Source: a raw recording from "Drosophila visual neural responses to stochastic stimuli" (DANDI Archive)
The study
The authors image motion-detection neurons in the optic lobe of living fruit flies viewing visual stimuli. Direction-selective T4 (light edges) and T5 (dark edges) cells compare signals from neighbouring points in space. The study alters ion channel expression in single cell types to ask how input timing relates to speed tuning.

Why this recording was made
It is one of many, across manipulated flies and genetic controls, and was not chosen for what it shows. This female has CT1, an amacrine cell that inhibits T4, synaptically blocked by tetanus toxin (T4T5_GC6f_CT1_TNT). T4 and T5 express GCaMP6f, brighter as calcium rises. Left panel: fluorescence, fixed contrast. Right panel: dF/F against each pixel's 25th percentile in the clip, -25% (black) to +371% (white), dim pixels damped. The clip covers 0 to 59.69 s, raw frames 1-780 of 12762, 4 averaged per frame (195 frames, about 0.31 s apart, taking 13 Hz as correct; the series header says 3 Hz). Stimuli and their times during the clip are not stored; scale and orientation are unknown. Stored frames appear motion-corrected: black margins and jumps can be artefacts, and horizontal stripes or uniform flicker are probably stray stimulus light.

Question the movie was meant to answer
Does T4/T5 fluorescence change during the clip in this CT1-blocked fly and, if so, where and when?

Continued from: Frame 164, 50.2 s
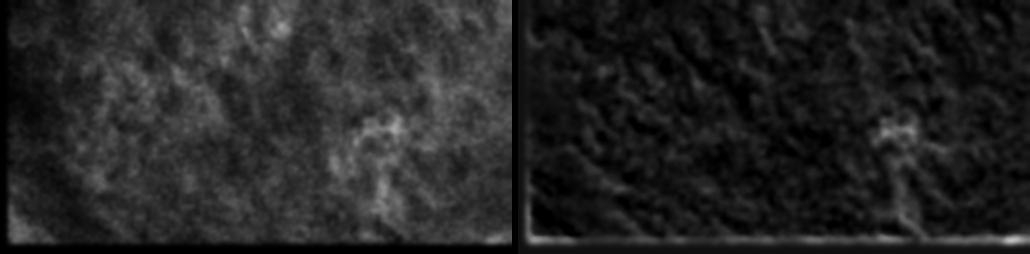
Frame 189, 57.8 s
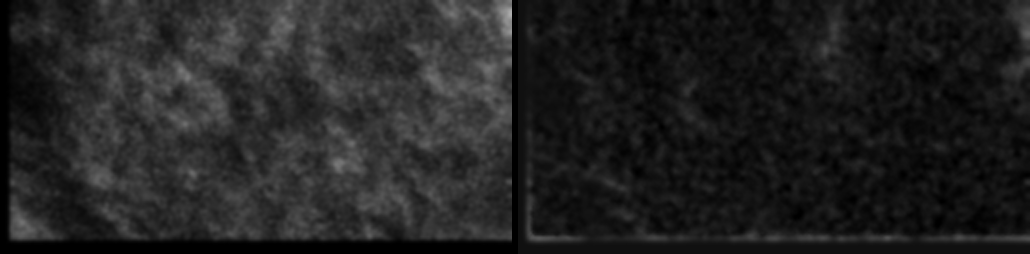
T4/T5 calcium rises again in several neurites already seen active, with near-silence between. At 50.8 s, beside the still-loaded far-half cluster, an elongated swelling at the strip border fills where one peaked at 43.1 s, and is dark by 51.4 s. By then the linked cluster has largely emptied and its stalk is faint, while a small bead beside it is loaded. At 51.7 s a fibre across the strip, a beaded neurite and a cluster of swellings light up together, retracing the outline of 24.9 s more weakly, then fade by 52.3 s. Such a repeat would be unlikely from chance overlap, so it strengthens the reading of one connected cell, or a tight bundle sharing input. At 52.6 s the far-half stalk fills strongly again up to a swelling just short of the old cluster, which stays weak. My reading of one arbor with its axon is therefore less secure there: the stalk may have its own drive, or calcium may have risen unequally within one cell.

By 54.2 s almost no distinct activity remains, and 55.4 s is equally quiet. From 56.0 s a beaded process near the opposite margin lights up, strongest at 56.3 s, with a weaker group beside the dim strip at 56.6 s; both have faded by 57.8 s, leaving a far-corner patch and faint neurites. Even without CT1 output, T4/T5 cells again return to near-silence between brief, local responses.

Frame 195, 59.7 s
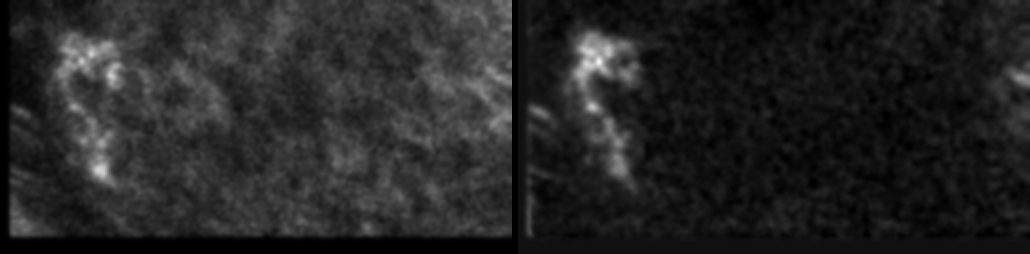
A large T4/T5 arbor beside the dim strip fills with calcium and stays loaded to the end of the clip. The far-corner patch fades by 58.5 s, as does a weak near-half group lit at 58.2 s. Then, within a third of a second, a dense tangle of swellings, a beaded neurite leading from it and a second cluster all light up at 58.8 s. Fibres in the strip switch on with them. The whole length rises too fast to show a direction, as expected if depolarisation opens calcium channels throughout one or a few cells, although neighbours sharing input would look similar.

The tangle strengthens through 59.7 s, so excitation probably continues. Resting neurites nearby hold their places, arguing against drift. At 59.7 s a separate group at the far margin also loads.

T4/T5 fluorescence therefore does change here, in local, mostly transient bursts. Recovery of this last one is not seen, and without stimulus times or controls none can be attributed to losing CT1 output.

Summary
T4 and T5 neurites compare excitation and inhibition from neighbouring points in space. Depolarisation probably opens their calcium channels, and pumps and exchangers then clear the calcium. This fly's CT1 output should be blocked by tetanus toxin, leaving other inhibition intact. T4/T5 calcium started low, then rose in small, separate groups from 0.3 to 11.7 s, including an ordered succession from mid-neuropil to the far side at 8.0-9.8 s. In the broadest response, at 12.0-13.5 s, activity filled about half of the near half by 12.3 s, and its oblique leading edge then moved on into the far half. Most groups emptied together by 14.2 s, rebounded weakly at 14.5 s and were quiet by 18.8 s. A second broad response at 25.2-25.8 s covered as much of the far half as the first, while one apparent cell loaded along its axon and boutons and was nearly dark by 26.2 s. Later responses were sparser, except for a band that moved from the far half through the centre to the near half at 46.2-48.0 s. Near-silence returned around 36.0 and 54.2 s. A large arbor switched on at 58.8 s and stayed loaded to the end. Moving edges could explain the ordered episodes, but several local inputs fit the irregular ones better.

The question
Yes: T4/T5 fluorescence clearly changes, in both raw signal and dF/F. The low state at 0.0 s contrasts with broad near-half activation at 12.3 s, widespread recovery by 14.2 s, a broad central and far-half response at 25.5 s, near-silence by 36.0 s, and a strong arbor beside the strip at 59.7 s. Both halves respond, usually in small groups at different times. The movie answers where and when clearly for strong events, less so for weak ones, for frames with slight misalignment such as 12.9 s, or for the strip hidden at 12.6 s. It cannot show what triggered the responses, separate T4 from T5, or measure the effect of blocking CT1, because stimulus times are missing. A recording from one unmanipulated control fly (Mi1 driver alone) also shows local, transient bursts, so their locality and prompt recovery say little about CT1.

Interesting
1. The oblique leading edge at 12.3 s moved outward by 13.2-13.5 s, and a band of activity crossed the same region in the opposite direction at 46.2-48.0 s. This fits edges crossing a retinotopic map in two directions, perhaps recruiting cells with different preferred directions. I am confident of both movements, not their cause. Mapping receptive fields and direction tuning would test it.

2. Axon, neurite and boutons load and empty together at 24.9-26.2 s, and much the same outline returns at 51.7 s. Depolarisation may engage calcium channels throughout a cell. I am fairly sure this is one cell or a tight bundle, since chance overlap would hardly repeat. Sparse labelling with faster imaging, plus voltage imaging, would test it.

3. Some swellings stay loaded after their thin links or neighbours empty, as at 13.2-14.2 s. This could reflect bouton size, local clearance or continued input. The difference is fairly clear, its cause uncertain. Brief, controlled depolarisation of single cells, with calcium decay measured against compartment size, would help; repeating it in controls would test whether CT1 matters.

